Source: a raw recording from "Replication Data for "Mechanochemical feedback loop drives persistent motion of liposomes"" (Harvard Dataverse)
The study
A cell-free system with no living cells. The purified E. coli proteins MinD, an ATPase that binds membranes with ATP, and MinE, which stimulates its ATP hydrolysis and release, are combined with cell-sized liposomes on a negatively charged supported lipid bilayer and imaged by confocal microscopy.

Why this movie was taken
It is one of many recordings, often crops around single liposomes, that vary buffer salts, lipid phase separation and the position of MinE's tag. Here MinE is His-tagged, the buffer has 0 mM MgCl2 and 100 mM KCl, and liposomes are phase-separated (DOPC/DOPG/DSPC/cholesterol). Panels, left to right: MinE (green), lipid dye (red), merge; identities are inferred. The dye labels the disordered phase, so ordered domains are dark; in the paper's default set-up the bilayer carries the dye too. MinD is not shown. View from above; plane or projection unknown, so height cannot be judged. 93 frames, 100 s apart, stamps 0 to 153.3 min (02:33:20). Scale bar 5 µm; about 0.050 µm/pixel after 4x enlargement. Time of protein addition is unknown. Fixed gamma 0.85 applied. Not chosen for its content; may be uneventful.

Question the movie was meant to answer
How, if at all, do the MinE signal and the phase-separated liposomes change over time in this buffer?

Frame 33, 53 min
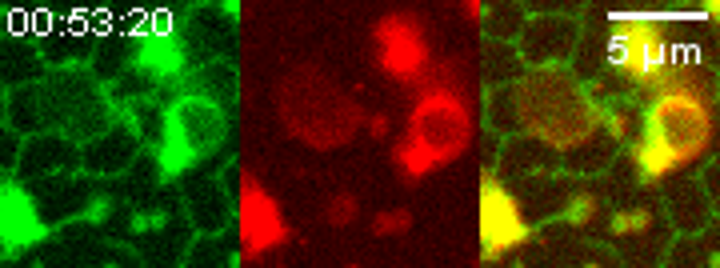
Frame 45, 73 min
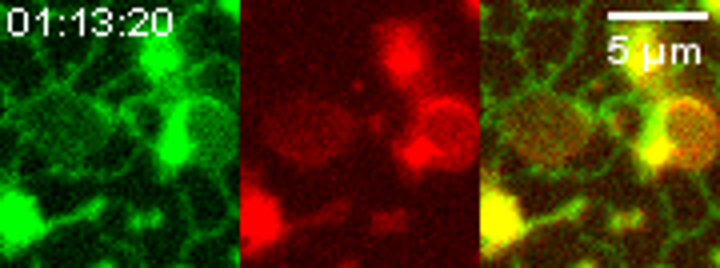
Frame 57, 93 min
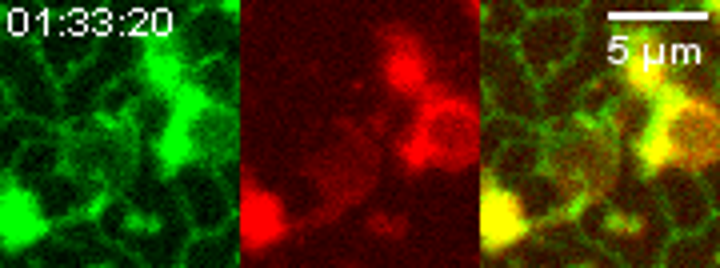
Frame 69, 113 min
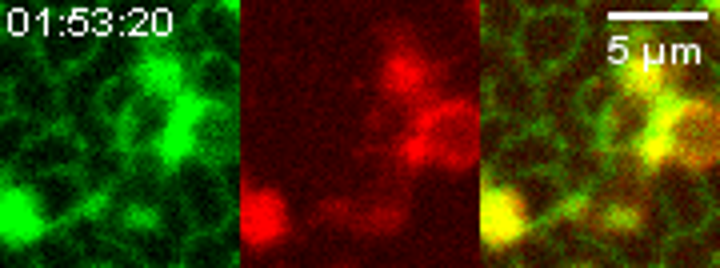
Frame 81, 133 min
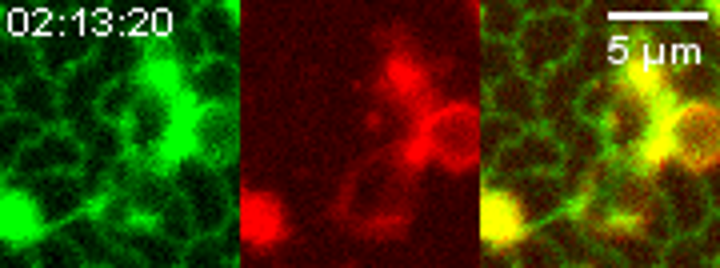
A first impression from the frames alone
A closed MinE contour forms around the faint liposome, shrinks as the liposome reverses, then breaks up. Seen: from about 78 min a continuous MinE line encloses the liposome. Before this, the liposome carried only haze and crossed the mesh without dragging it. The contour is wider than the dye disc at 78–82 min (roughly 5 µm against 4 µm, read from the contact sheets). It narrows toward about 4 µm by 87–92 min, offset to the trailing side, and then fragments. Over the same period the liposome ends its long lateral drift and moves back diagonally toward the MinE-rich tube. Inference: MinE may assemble at the boundary of the liposome–bilayer contact, where two charged membranes come close, and this boundary may recede unevenly as the liposome peels away. A closed contour that forms before a reversal could reflect two-way coupling between the Min pattern and liposome motion. Mesh lines passively rearranging around an obstacle could look the same.

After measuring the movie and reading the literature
Moving liposome briefly wears a closed protein rim
In one liposome, a mesh of the bacterial protein MinE gave way for about 15 minutes to a smooth patch with a closed bright border, part of it moving with the liposome and part an older fixed strand, and in that one area a similar mesh was visible again afterwards.

The imaging plane is unknown, MinD is absent, and this is one event; the cause cannot be tested on this file.

MinE forms a nearly static mesh on the bilayer, and a faintly dyed liposome slides across it. The first reader saw a closed MinE line form around the liposome, shrink and break up. That is confirmed. The line is closed from 77-78 min to about 92 min and shrinks from 5.6 x 3.7 to 3.9 x 3.1 um. On liposome-free mesh, 0 of 69 placements gave a comparable loop, though the placements are not independent and the real loop was seeded by hand.

The loop is a composite. Its lower edge is a strand that was already there and stays from frame 20 to 64; its upper and left edges travel, the upper one traceable from about frame 32. It closes as the dye front reaches the fixed strand. The suggested link to a reversal does not hold: rightward motion starts by frame 45, before closure at frames 47-48, and the downward drift continues.

Of five other movies, one shows a closed rim. In that movie (3841-3) it strengthens around a liposome that has stopped and lasts to the end. Here, by contrast, the liposome moved faster during closure than just before, and an earlier slow phase brought no closed loop. Closure is therefore tied neither to arrest nor to turning in general.

Inside the loop the MinE mesh loses contrast: similarity to the earlier mesh falls from 0.73 to 0.02, then rises to 0.85, with shifted comparisons at most 0.58 across boxes. Of two transited areas, only this one recovered; the upper area gave 0.55 during passage and 0.11 after. The interior is smooth in frames 49-53 but not in the last closed frames. Correlations use averages of three frames, but single-frame strand contrast agrees (3-6, from 17-40). If the movie is a maximum projection, MinE on the liposome could simply bury the strands. Loss and regrowth are therefore not established.

The best account, at about 50%, is a MinE line at the edge of the liposome-bilayer contact, with the front held at a strand; holding is inferred from timing. The nearest paper opened, PMC7986748, reports MinDE-driven spreading and contact loss of flat vesicles, without a closed line or static mesh in the passages read. The source paper could not be read; its title and a later summary show that Min-liposome feedback is its subject, so a rim may well be described there.

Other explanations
1. Mesh hidden, not lost (about 40%, independent of the others). The plane is unknown. In a maximum projection, haze of about 64 inside the loop would bury most of strands averaging about 74 there, so projection alone could produce the loss and the 'return in place'. Additive haze in a single plane would not.
2. Passive mesh strands only (about 20%). For: lower edge is an old strand, and the moving edges stop near old strand positions. Against: about 2.8-3 um of travel, and 0 of 69 comparable loops on bare mesh.
3. MinE on the liposome's own membrane seen as an outline (about 20%). For: 3739 crops show MinE on liposome membranes. Against: the outline is offset from the dye and includes a static strand; an undyed domain weakens this.
4. Closed contour drives the turn (about 5%). Against: rightward motion starts by frame 45, closure is at 47-48. Tethering to the bright tube or aggregates was not tested.
5. Focus change, bleaching or splice (under 3%). Background and neighbouring strands are steady.

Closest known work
Nearest opened: PMC7986748 (passages). Same: MinDE, membranes adhering to a supported bilayer, Mg-free buffer, contact area that changes. Differs: oscillations and flat vesicles; no closed MinE line or static mesh in the passages read. Left as possibly new: a rim made of one moving and one static part around a moving liposome, and mesh seen in the same place before and after.
PMC12378535 (opened, passages): light-controlled vesicle adhesion; mentions Min-driven vesicle motion only in summary.
PMC6158289 (not opened, abstract): MinDE transports membrane-attached proteins.
PMC8155659 (not opened, abstract): MinD affinity alters patterns on flat membranes.

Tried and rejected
A contour tracer without continuity jumped to neighbouring mesh from frame 51; replaced. Dye segmentation merges with other objects from frame 55, so later positions are unused. A mesh box that included the static strand gave 0.44 during passage and was narrowed afterwards; the narrower boxes were chosen after seeing the first result. The upper box did not recover (0.11, best 0.30 at a shift of 2 pixels). Untouched boxes gave 0.83 and 0.58, the second with a shifted maximum of 0.75, so it is a weak control. The 3841-3 tracer uses a fixed centre and is unreliable before the liposome arrives.

